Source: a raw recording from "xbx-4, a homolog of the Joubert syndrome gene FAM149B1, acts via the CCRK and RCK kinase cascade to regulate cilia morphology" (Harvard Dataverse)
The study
The authors examine XBX-4 in sensory cilia of live C. elegans, in wild type and in dyf-18 mutants (DYF-18 is the worm CCRK kinase). The deposit holds GFP time-lapses of AWA, amphid and phasmid cilia, with kymographs and particle velocity measurements.

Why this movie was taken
It is one of several wild-type AWA recordings, made to look for XBX-4 movement in cilia and compare it with dyf-18 mutants. All deposited recordings are included, also those the authors filed as not moving or discarded; which group this one belongs to is not stated. It shows the head of a live wild-type worm. Grey is XBX-4::GFP, expressed from a gpa-4-derived AWA promoter (inferred from the file name); dendrites and tissue autofluorescence may also appear. No label marks the cilia. Single plane, one channel (488 nm), 101 frames 0.301 s apart, 0 to 30.1 s; 512 x 512 px, 0.133 µm per pixel. No stimulus is recorded; age, immobilisation and orientation are unknown. Frames are lightly smoothed, with fixed contrast, gamma 0.52 and no bleach correction; the brightest spots may clip. The stack was probably motion-aligned, so shifting black edges and whole-image jumps or rotations can be artefacts.

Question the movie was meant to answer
Where is XBX-4::GFP in the AWA neuron of a wild-type worm, and does any of the signal move along the cilia during the recording?

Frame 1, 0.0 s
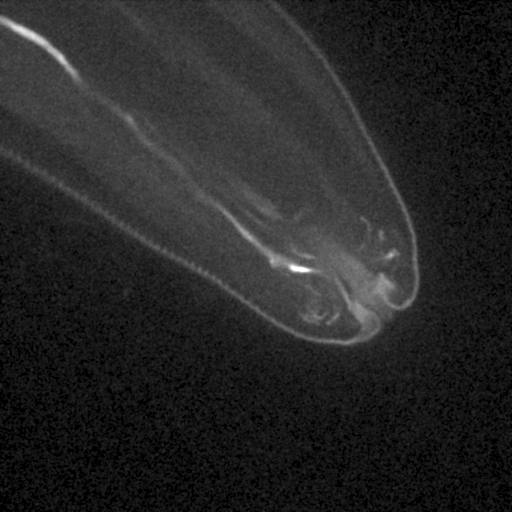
The system is AWA, an olfactory neuron of the worm's head that detects attractive odours such as diacetyl. Its dendrite runs to the nose and ends in a cilium that, in other work, has a short stalk of roughly 2.5 µm (PMC11593760) and up to about 80 fine branches embedded in sheath glia rather than open to the outside (PMC3965213). Intraflagellar transport (IFT) moves material along such cilia: kinesin-2 motors carry cargo outward and dynein returns it, typically at around a micrometre per second. In AWA, an IFT protein was seen moving in the stalk but very rarely in the branches, and adult AWA cilia kept their gross shape for a day without IFT (PMC11593760). XBX-4 is the worm homolog of a Joubert syndrome protein, and the recording asks whether it travels like IFT cargo or stays put; the comparison with *dyf-18* tests for dependence on the CCRK kinase.

At the start, XBX-4::GFP fills the dendrite unevenly, brightly where it enters the view and faintly to moderately nearer the nose, and is most concentrated in a segment about 3 µm long just beyond a small swelling at the dendrite's end. The swelling is probably the periciliary compartment and the segment the ciliary stalk, whose known length it matches, though no ciliary marker confirms this. Weaker curved threads on both sides of the mouth are probably AWA branches; one AWA cilium can spread into both dorsal and ventral lips (PMC3965213), so the partner neuron need not be involved. Uneven dendrite brightness may reflect depth in this single plane, and the cuticle and mouth lining probably autofluoresce. One frame cannot show movement.

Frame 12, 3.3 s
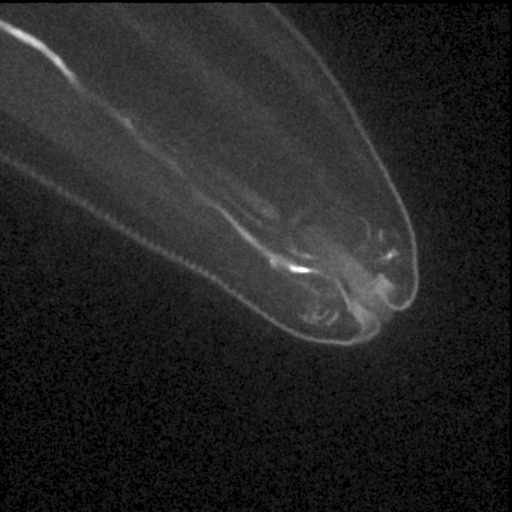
AWA keeps its XBX-4::GFP distribution essentially unchanged over these 3.3 s: the protein stays concentrated in the presumed ciliary stalk, and no distinct particle can be followed out of it toward the nose or back into the dendrite. At typical IFT speeds, cargo could have crossed this roughly 3 µm segment in that time, so a bright, sparse particle should have had time to show. The persistence of the segment does not by itself mean that XBX-4 is retained there, because balanced entry and exit, or a few dim particles against a bright and partly clipped background, would look the same.

The small thickening partway along the dendrite also keeps its place relative to its surroundings, so it is more likely a fixed varicosity, a bend or a crossing process than a travelling vesicle. The dendrite and body wall behind the nose shift together by a fraction of a micrometre while the nose keeps its angle, which points to slight head movement. The distal threads keep their arrangement, and their small changes in clarity probably reflect focus.

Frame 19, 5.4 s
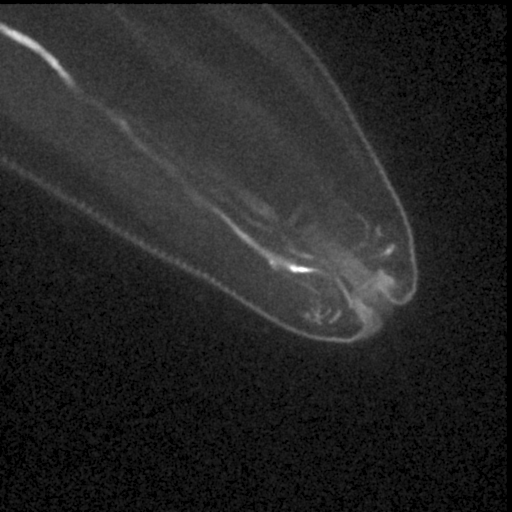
The worm bends its nose: from about 4.5 s the nose tip swings toward the opposite lip's side, reaching about 3° by 5.4 s, while the head farther back turns by well under 1°. Because the nose turns and the rear hardly does, this is a real bend in the tissue rather than a rotation of the whole image. It is probably a small head or nose muscle contraction, though nothing here reports muscle activity. The lips move by roughly half a micrometre relative to the cilium, which lies near the hinge, and this should not be counted as transport.

AWA still holds XBX-4::GFP in the same short segment just beyond the swelling at the dendrite's end, with no clear spot leaving it in either direction. The fine threads in the lip on the same side as that segment now resolve into a small forked cluster, sharper as the nose bends. They keep their arrangement and total signal, so branches of the presumed AWA cilium are probably coming into the focal plane, rather than growing or filling with new XBX-4. The forked shape modestly supports the branch interpretation.

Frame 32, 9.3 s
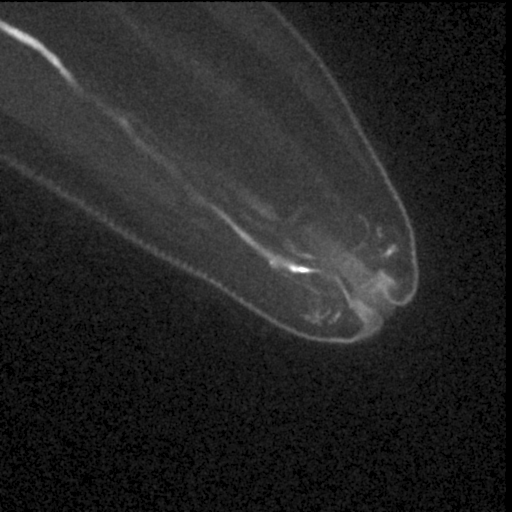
The nose completes its small bend and starts to straighten: the swing reaches nearly 4° at about 7 s and has relaxed to about 2.6° by 9.3 s. A quick onset followed by a slower return would fit a brief contraction and relaxation of head muscle, which is a guess from the motion alone.

AWA keeps XBX-4::GFP in the same place throughout: the presumed ciliary stalk stays the brightest part of the ending, and no discrete spot advances from it toward the nose or returns into the dendrite. Its length and taper also hold, so XBX-4 is not visibly redistributing, though turnover within the segment would not show.

A very faint thread lies between this segment and the forked cluster in the nearby lip, and it reappears in the same position at several moments. It is probably a ciliary branch near the limit of focus, supporting the idea that the cluster belongs to this AWA cilium. The cluster is sharpest near the peak of the bend and softens as the nose straightens while its forks keep their arrangement, which fits a focus change better than branch retraction or loss of XBX-4.

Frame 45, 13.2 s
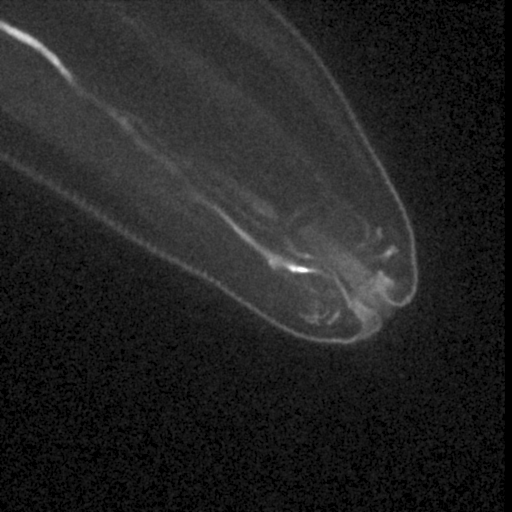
The nose settles: it straightens a little further, to about 2° from its starting direction by 12 s, and then holds there. It therefore does not return fully to its first posture.

AWA shows no visible transport of XBX-4::GFP meanwhile. The presumed ciliary stalk remains the brightest part of the ending, with the same length and position, and no spot can be followed out of it or along the dendrite. Retention of XBX-4 and balanced or dim traffic within the bright signal both remain possible, since steady shape does not separate them.

Small changes elsewhere look optical. The forked cluster in the nearby lip shows more curved, arc-like strands, and faint arcs beside the mouth lining are clearer, but no signal travels between these sites. This fits a slight focus change revealing different parts of fixed structures better than branch remodelling or XBX-4 delivery. The arcs beside the mouth may be AWA branches or autofluorescent tissue.

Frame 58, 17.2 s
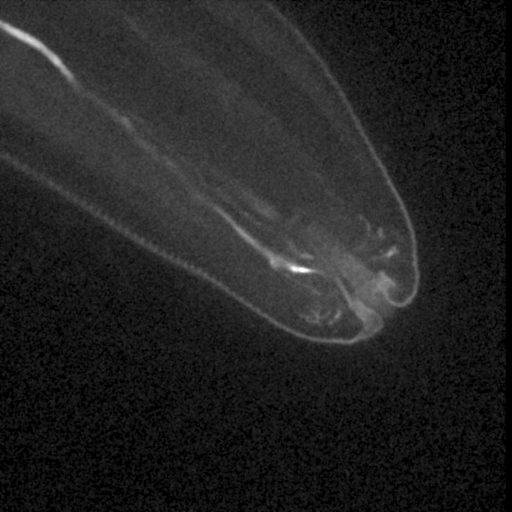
The nose and head hold almost still for these 4 s, giving the steadiest view so far of AWA's ending, and XBX-4::GFP still shows no directed movement. The presumed ciliary stalk keeps its length and taper, and no spot can be followed along it or back down the dendrite. Its brightness has slipped by roughly a tenth since the start, but the whole head has faded by about a sixth, so photobleaching explains the loss without any XBX-4 leaving. Dim or balanced traffic within the bright signal remains possible.

The arcs beside the mouth lining fade, while a thin strand in the opposite lip becomes clearer. The faint thread between the stalk and the nearby forked cluster also shows again in its earlier position. Different structures sharpen and fade in place without travelling signal, which supports a focus explanation over branch remodelling or XBX-4 delivery. A very faint second process also runs beside the dendrite from the mid-dendrite thickening toward the nose, so the thickening may be where two processes meet or cross.

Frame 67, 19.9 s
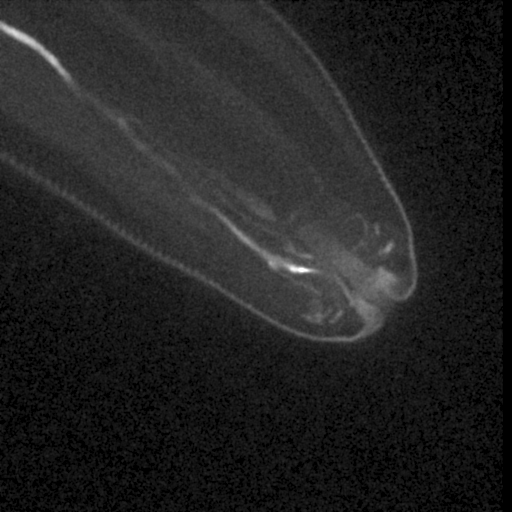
The worm starts a second, faster nose bend at about 19.3 s, after more than 7 s of holding still. The nose tip swings a further 3° toward the opposite lip's side by 19.9 s, while the head behind turns very little, so the nose is bending on the rest of the head near the cilium. This is probably head or nose muscle activity; no stimulus is recorded, so its trigger is unknown.

AWA holds its XBX-4::GFP in the presumed ciliary stalk through the onset, with length and taper unchanged, and no discrete spot can be followed out of it, back along the dendrite or through the lip threads. Dim or balanced traffic is still possible.

The opposite lip's thin strand now appears as a more complete curl, while the forked cluster in the nearby lip looks more joined at its base. The faint thread leading toward that cluster is also clearer, in its earlier position, supporting a continuous branched ending. The bend probably brings different parts of fixed, curved branches into focus; branch growth or XBX-4 delivery is less likely, since no signal travels into them.

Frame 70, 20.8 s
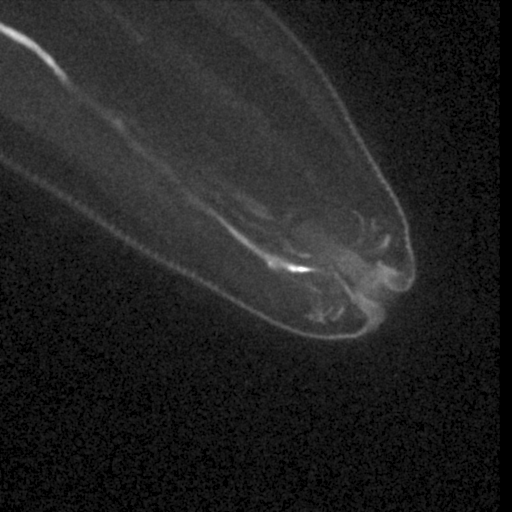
The nose bend deepens quickly: the tip swings about another 4° toward the opposite lip's side in 0.9 s, carrying the lips roughly 0.5 to 1 µm, while the presumed ciliary stalk stays at the hinge and the head behind keeps its angle. AWA's distal branches are therefore being carried by moving tissue while the cilium's base is not.

AWA still keeps its XBX-4::GFP in the stalk, whose length and taper hold, and no spot leaves it toward the nose or the dendrite. At typical IFT speeds a particle would cover only about a micrometre in this time, so the interval says little about transport.

In the opposite lip, the curl opens into a separate arc by 20.5 s and the neighbouring short strand looks longer and hooked by 20.8 s. The nearby cluster shows more distinct forks. These changes come with the bend, which probably exposes different parts of curved AWA branches; remodelling or XBX-4 delivery would not be expected to keep pace with the tissue.

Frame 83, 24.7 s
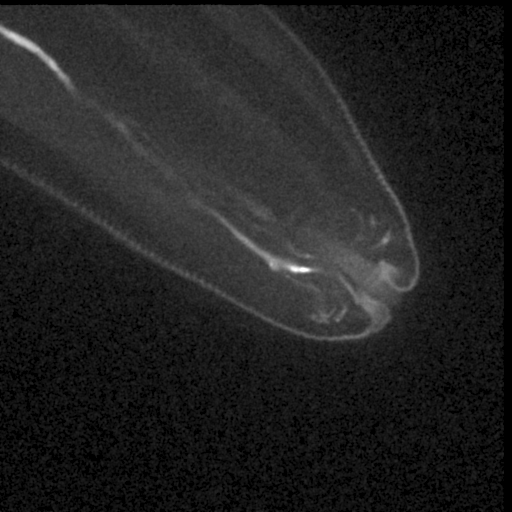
The nose reaches the end of its bend and begins to come back: it peaks near 13° from its starting direction at about 22.6 s, then relaxes to about 11° by 24.7 s, while the head farther back turns by less than 1°. The bend took about 3 s to develop and is reversing more slowly, which would fit muscle contraction followed by relaxation, though muscle is not reported here.

AWA keeps XBX-4::GFP concentrated in the presumed ciliary stalk, with the same length and taper, and no discrete spot can be followed out of it or along the dendrite. The terminal swelling is brighter by up to a fifth than just before the bend. It brightens in place, so a shift in focus explains this better than a pulse of XBX-4 arriving from the dendrite.

The faint thread toward the nearby forked cluster is now clearer, curving away from close to the base of the bright segment. It is probably an AWA branch arising low on the cilium, although its junction remains unresolved. The opposite lip's arc fades as the nearby cluster stays sharp, as expected if the bend lifts one set of branches out of the focal plane and brings the other in.

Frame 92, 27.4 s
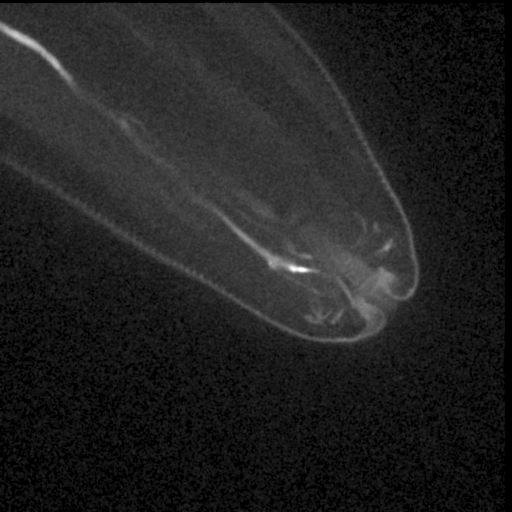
The main event is mechanical: the nose is straightening. Both lips swing back about 1 µm toward the nearby lip's side, with the return speeding up after about 26 s, so that the bend falls from about 11° to 6.5°. The dendrite farther back shifts much less. That mismatch cannot come from whole-image rotation and shows the worm moving its nose on its head, probably as head muscle relaxes.

AWA still retains its XBX-4::GFP pattern through this: the brightest segment, the presumed ciliary stalk, keeps its length and taper, and no discrete spot can be followed along it, into the lip threads or back down the dendrite. Dim or balanced traffic remains possible.

The branches move with the tissue. The nearby cluster spreads into a clearer fan, the opposite lip's arc reappears, and the faint thread from the ciliary base dims without losing its place. No signal travels between these sites, so bending through the focal plane explains these changes better than branch remodelling or XBX-4 transport.

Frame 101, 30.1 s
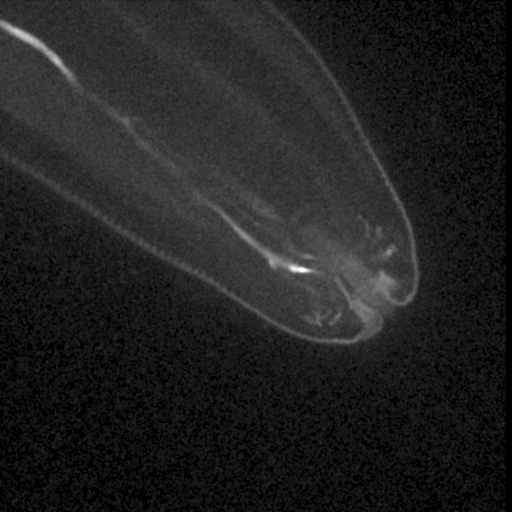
AWA ends the recording with XBX-4::GFP still concentrated in the presumed ciliary stalk, beside a weaker dendritic signal and faint distal branches. No discrete spot can be followed in either direction along the dendrite's end, the stalk or the stretch just beyond over the whole 30 s, although a lone spot about 10 to 15% brighter than its surroundings, moving near 0.8 µm/s, should have stood out. The result is stable localisation without resolvable transport. This does not separate a retained pool from balanced turnover, which would need photobleaching. The slow fading of the stalk is no greater than that of the whole head, about 23% by now, so bleaching accounts for it.

The nose finishes most of its return, from 6.5° to about 3° of bend, slowing after 28.5 s and ending close to where it stood before the large swing. The nearby cluster keeps its forks but looks finer and dimmer, and the mid-dendrite thickening sharpens in place. The relaxing bend probably changes the focus at both, as no XBX-4 signal travels into or out of them.

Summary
AWA is an odour-sensing neuron whose dendrite ends at the nose in a cilium, known from other work to have a short stalk and many fine branches, with intraflagellar transport (IFT) visible mainly in the stalk (PMC11593760). From 0 to 30.1 s, XBX-4::GFP stayed most concentrated in a segment about 3 µm long beyond the dendrite's terminal swelling, probably that stalk. Weaker signal filled the dendrite and thin, curved threads in both lips, probably branches of this cilium, since one AWA cilium can reach both dorsal and ventral lips (PMC3965213). The segment's length and taper held, and its slow fading was no greater than the whole head's, about 23%, so bleaching accounts for it.

The main event was mechanical. The nose bent on the head twice toward the opposite lip's side: about 4° between 4.5 and 7 s, partly relaxing by 12 s, then from 19.3 s to a peak near 13° at 22.6 s, returning to about 3° by the end. The head behind turned by less than 1°, so this was bending of the worm rather than image rotation, probably through head muscle, which nothing here reports. During each bend the nearby lip's threads sharpened, and in the larger one the opposite lip's faded. Signal summed over each group changed by only a few per cent beyond bleaching, which fits focus changes better than remodelling or XBX-4 delivery.

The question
The movie answers the question partly. Location is fairly clear: XBX-4::GFP is in the dendrite and is strongest in the presumed ciliary stalk throughout. Its presence in distal branches is probable, because the forked lip cluster fits AWA's known shape and a faint thread links it toward the stalk; another wild-type recording of this set shows a bright stalk dividing into branches on two sides. No ciliary marker confirms either compartment.

I saw no directed movement along the cilium. Following the signal along the dendrite's end, the stalk and just beyond for all 30 s gave no track in either direction, while a lone spot about 10 to 15% brighter than its surroundings, moving near 0.8 µm/s, should have stood out. Dimmer or crowded particles, balanced traffic, clipping in part of the stalk, and the fine branches, which were not traced this way, leave room for movement that cannot be seen. A steady pool and a continuously exchanging one would look alike here; photobleaching would separate them.

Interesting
1. XBX-4 is much stronger in the stalk than in the branches. AWA may retain it there, or a thicker stalk with more membrane or axoneme may simply hold more protein in focus. I am confident of the contrast, unsure of the cause. Test: compare with a transition-zone marker, an IFT protein and a membrane marker in z-stacks, then photobleach the segment.

2. A faint thread curves from near the base of the bright segment toward the forked cluster in the nearby lip. It is present throughout and clearest at 24.7 s, near the larger bend. It could be a branch arising low on the cilium, or one from the periciliary compartment, where ectopic branches form when IFT is lost (PMC11593760), although this worm is wild type. Confidence that it is a fixed process is fairly high, but its origin is unresolved. Test: super-resolution z-stacks with membrane and ciliary-base markers.

3. A second, much fainter process runs beside the dendrite from the mid-dendrite thickening toward the nose, and is present throughout. It could be the partner AWA's dendrite out of focus, a side branch, or another amphid process, and the thickening may be where the two meet or cross. I am fairly sure both are stationary, but unsure of their identity. Test: z-stacks with AWA labelled on one side only.

